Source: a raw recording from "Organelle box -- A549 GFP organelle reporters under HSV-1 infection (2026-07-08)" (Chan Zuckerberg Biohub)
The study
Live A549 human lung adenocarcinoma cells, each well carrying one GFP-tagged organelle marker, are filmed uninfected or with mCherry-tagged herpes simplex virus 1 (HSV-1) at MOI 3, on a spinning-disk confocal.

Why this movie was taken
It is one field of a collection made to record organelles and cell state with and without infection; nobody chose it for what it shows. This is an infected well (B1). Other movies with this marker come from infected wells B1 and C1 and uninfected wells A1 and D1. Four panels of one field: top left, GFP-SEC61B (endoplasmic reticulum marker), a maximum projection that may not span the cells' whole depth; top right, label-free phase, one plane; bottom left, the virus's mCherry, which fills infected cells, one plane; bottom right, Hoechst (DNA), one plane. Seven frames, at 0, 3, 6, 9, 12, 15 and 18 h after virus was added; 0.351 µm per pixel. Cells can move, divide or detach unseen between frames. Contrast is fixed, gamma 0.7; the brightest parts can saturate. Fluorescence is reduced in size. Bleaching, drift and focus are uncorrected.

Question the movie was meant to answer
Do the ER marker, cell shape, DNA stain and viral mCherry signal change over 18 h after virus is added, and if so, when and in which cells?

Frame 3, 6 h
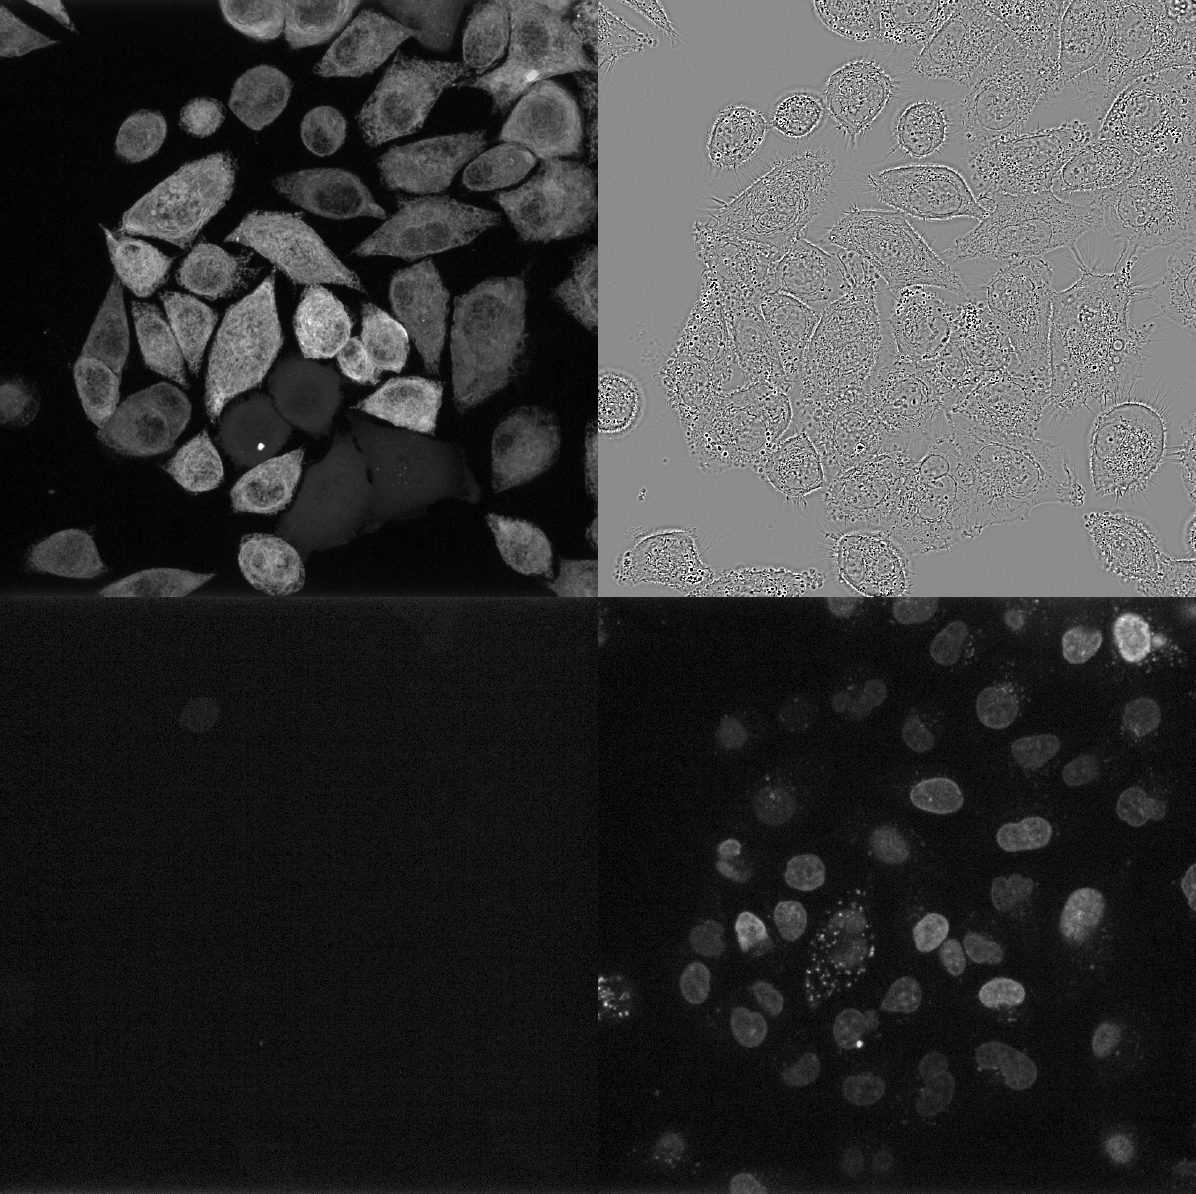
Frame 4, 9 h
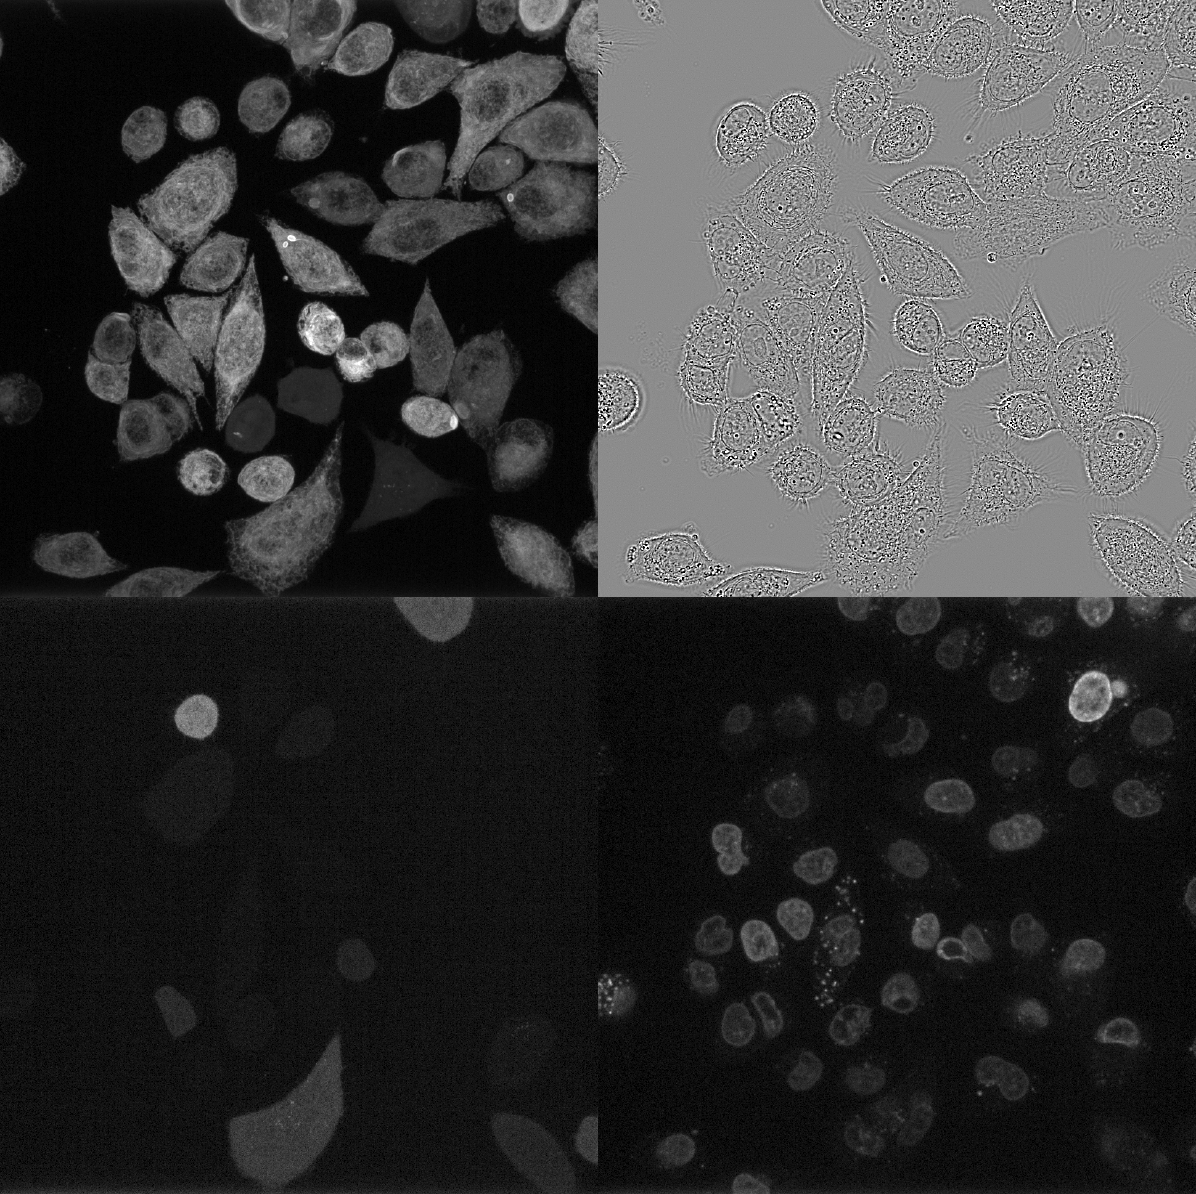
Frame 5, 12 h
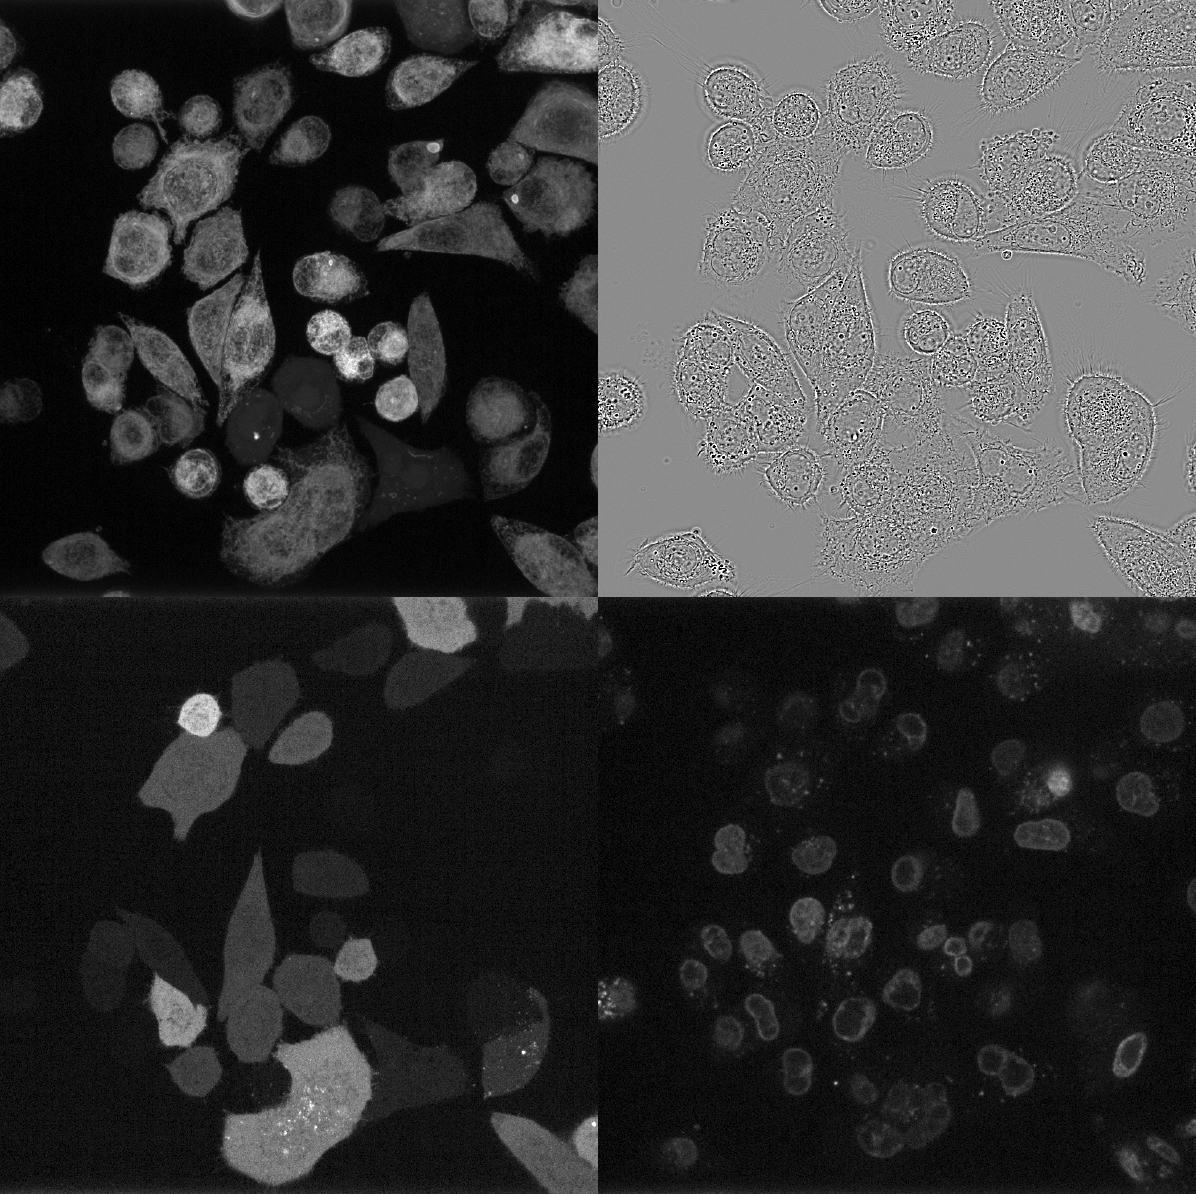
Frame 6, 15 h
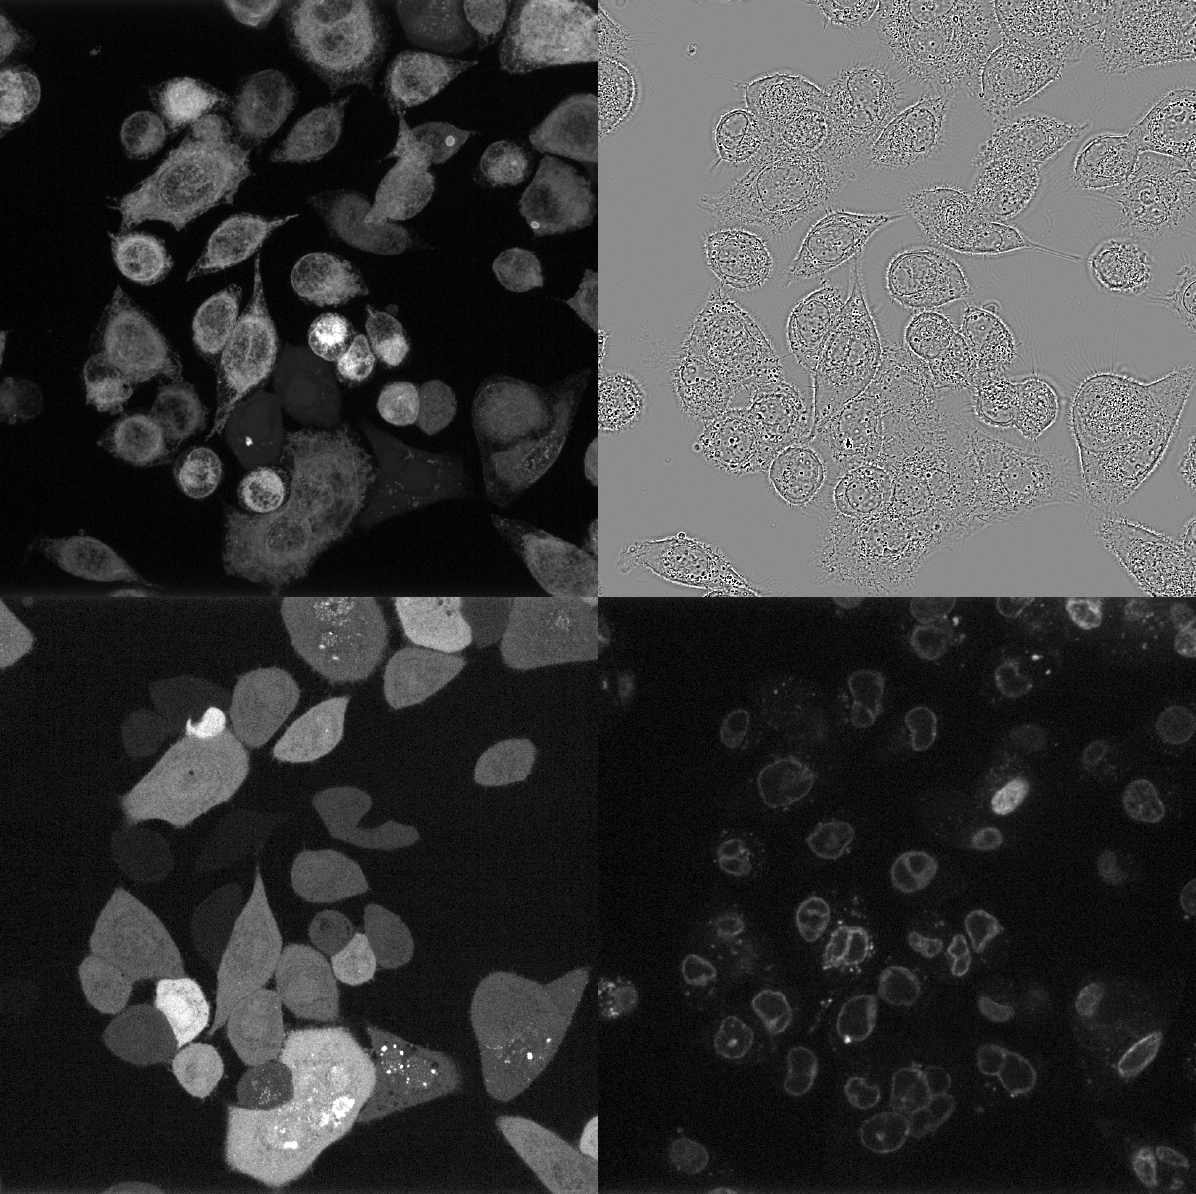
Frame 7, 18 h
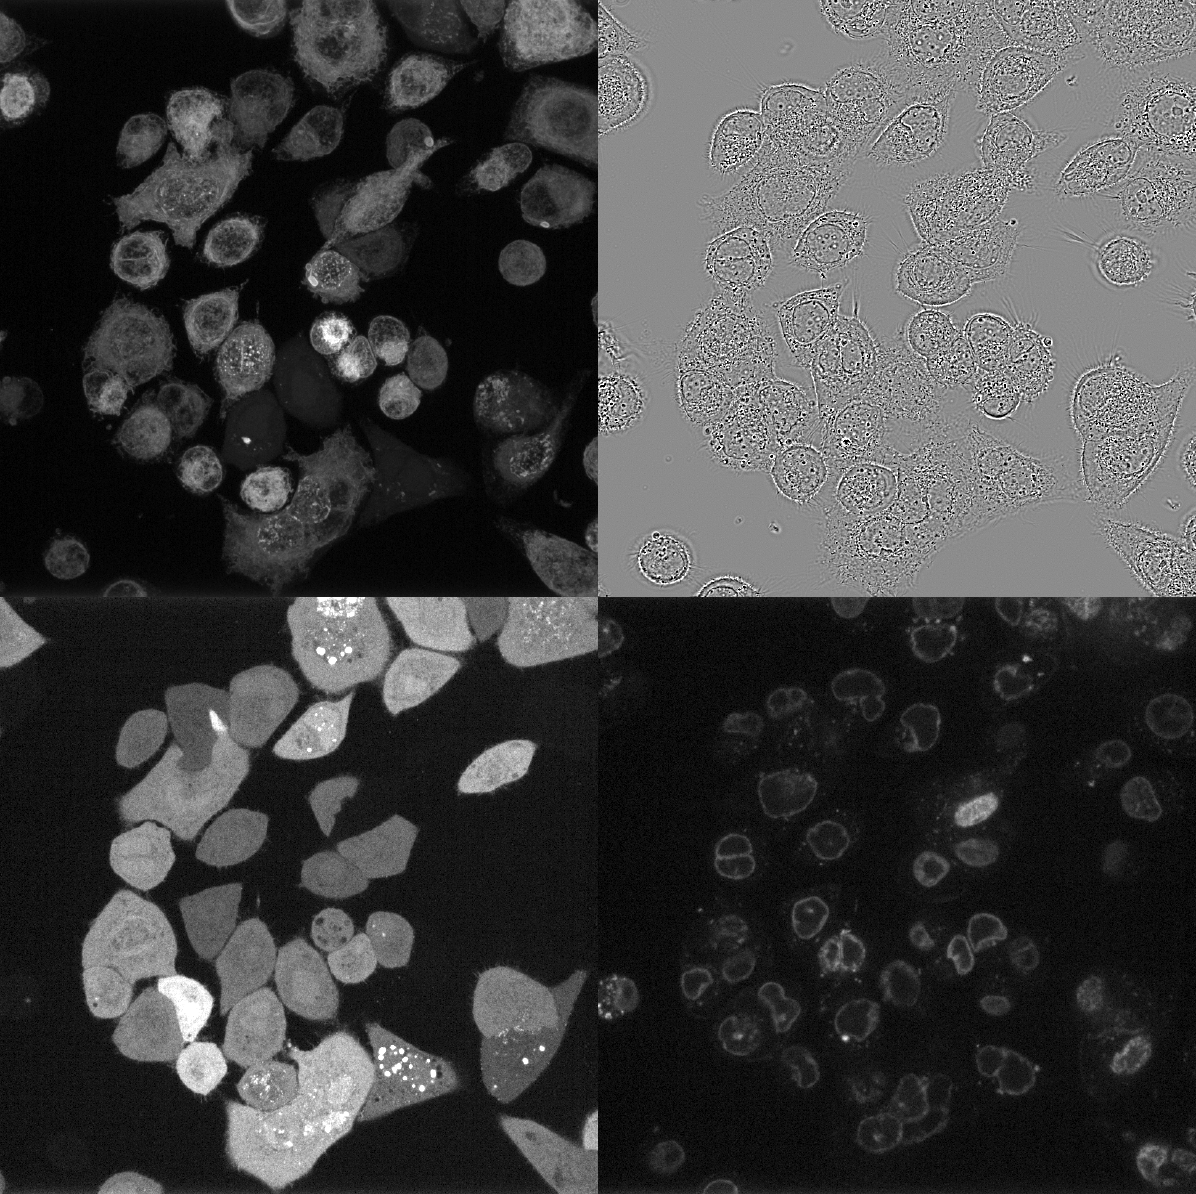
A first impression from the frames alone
SEC61B forms coarse puncta and sharp contours over nuclei late in expression. The frames show the marker changing from a smooth ring with a dim nucleus to puncta, lines or sharper outlines over several mCherry-positive nuclei, first in one of the paired cells at 15 h and in more cells at 18 h. Per the notes this recurs in infected and not in uninfected fields. Known: HSV-1 remodels lamina and inner nuclear membrane for egress, and envelope folds are described for Us3-null virus. Inference: folds or invaginations of the nuclear envelope carrying an ER protein, or ER clumps above the nucleus, which a projection cannot separate.

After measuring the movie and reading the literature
ER marker clumps over nuclei late in herpes
By 18 hours after herpes simplex virus was added, 21 of 102 scored nuclei in infected wells, against 0 of 98 in uninfected wells, had a marker of the endoplasmic reticulum gathered into coarse bright spots over them, and lines of the same marker followed folds in the DNA rim; whether the spots lie inside the nucleus or on its surface is not known.

The tests that would place the spots, single z-slices, lamin or egress-complex labels and EM, cannot be run on these movies, and no control cells matched the round single-cell shape. What follows is firm on occurrence and open on site and cause.

In uninfected A549 cells the ER marker SEC61B surrounds a dim, smooth nucleus for 18 h. In infected wells it changes late: coarse puncta, bars and lines appear over the nucleus while nearby cytoplasm stays comparatively even. Nuclei with at least eight strong spots go from 1/118 at 0 h to 5/119 at 12 h, 13/107 at 15 h and 21/102 at 18 h; controls have none, 0/98 at 18 h. Scoring by eye gives 22/101 v 0/95. All four infected fields, two wells, show it. In well C1 the count on a six-spot rule is level from 15 to 18 h, so a steady rise is not general. It is a minority state: even of nuclei with mCherry above 0.1, 43/152 qualify, against 2/57 below.

Lines and puncta are different things. In strongly septate infected nuclei the marker's lines follow DNA septa in 43/51, against 26/48 in controls. This supports chromatin-lined envelope folds. Puncta gain nothing from that: the match is equal with or without spots, and in the elongated cell it falls from 0.55 to 0.05 as puncta appear. The sharper rim is partly shrinkage, being nearly complete by 9 h.

Could the display produce it? The maximum projection could turn ER clumps above or below the nucleus into apparent nuclear puncta, and can add overlap in thickened cells. It does not alone explain the infected-only, late pattern, since controls and early frames are projected alike. Bleed-through is unlikely. Puncta are denser at the nuclear edge, as a projected shell would be, but rim ER would give this too. Rounding is unlikely to suffice, yet the matched test is small and the most isolated class uninformative.

The nearest paper opened, on KSHV, shows VAPA puncta and tubules with expanding nucleoplasmic reticulum. In HSV-1, aberrant invaginations are described after ESCRT-III or DDX3X depletion, CHMP4B puncta exclude calnexin, and tomography sees little change in nuclear form. What is left as new is SEC61B, HSV-1 and timing in live cells; an unread paper on UL34 and ER architecture may narrow that. The archive's z-stacks can settle inside or outside.

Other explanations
1. ER clumps or sheets on the outer nuclear surface, no invagination (puncta, about 35%). For: projection; ER condensation at the rim is cited as an HSV-1 effect (PMC9262197); puncta do not track DNA septa. Against: nothing decisive.
2. Degeneration, ER vesiculation or aggregation of the tag in dying cells (about 18%). For: late, a subset. Against: many positive cells keep outline and mCherry fill. Untested.
3. Rounding alone (about 5%). Against: in well-spread or elongated outlines puncta still occur (34/184 other-shape nuclei late have >=8 spots), and round single infected cells at 3-9 h have 0/26 v 2/21 late. But that late difference is tiny, controls had 0 round single cells, and with an isolation proxy the most isolated class is unhelpful: 6/49 late v 4/59 early v 0/8 control. So a matched uninfected rounded control is missing; 'would refute' clause 2 is not fully tested.
4. Imaging artefact (about 2%). Spotted and smooth nuclei share frames; fine-scale correlation with mCherry -0.04 and DNA 0.06 in 17 positive nuclei. Mixed: the DNA correlation ranges from -0.28 to 0.32.

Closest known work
Nearest opened: PMC12548478 (passages). KSHV reactivation expands nucleoplasmic reticulum; ER protein VAPA becomes bright puncta and tubules through the nucleus, in maximum projections. Same: herpesvirus, ER membrane protein, puncta and lines. Differs: KSHV, fixed, 72-96 h, lamin co-stain and EM. Left as new: SEC61B, HSV-1, live timing, per-field counts.
PMC6107581 (passages): in HSV-1, CHMP4B puncta at the rim associate with lamin but not calnexin; ESCRT-III depletion gives UL34/lamin puncta and INM invaginations. Same virus; needs depletion for the aberrant puncta, and the calnexin result speaks against equating the two.
PMC6406291 (passages): VAPB enriched at the rim in HSV-1; no coarse puncta in passages read.
PMC9892522 (passages): herniations on DDX3X depletion, wild-type HSV-1.
PMC9262197 (passages): soft X-ray tomography finds no dramatic change in nuclear shape or envelope integrity in HSV-1, against gross folding; other cell type. Cites ER condensation at the rim.
PMC6080407 (passages): nuclear membrane-ER relation by EM.
PMC4306828, PMC6681629 (abstracts only): Us3-deleted virus; nuclear membranes proliferate.
PMC5446647 (Maeda 2017, UL34 and ER architecture; title only, could not be opened): possibly the closest HSV-1 precedent.

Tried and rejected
A 98th-percentile contrast measure was inflated by single inclusions present from 0 h. A low-threshold nucleus-v-cytoplasm score flagged 17/102 infected but also 3/98 controls at 18 h, and 12/125 v 4/80 at 3 h. Loose spot thresholds counted ER texture. Dependence on mCherry level: rho 0.30, -0.03, 0.25 by field and 0.08 at 18 h; not claimed beyond rarity below 0.1 (2/57 v 43/152 at 15-18 h, >=6 spots). Hoechst ring ratio gave invalid values. A first run of the shape, rim and septum test returned no output and the second stopped before the septum part; it was completed in a check. Spots in very dim GFP cells are cytoplasmic and were not counted.

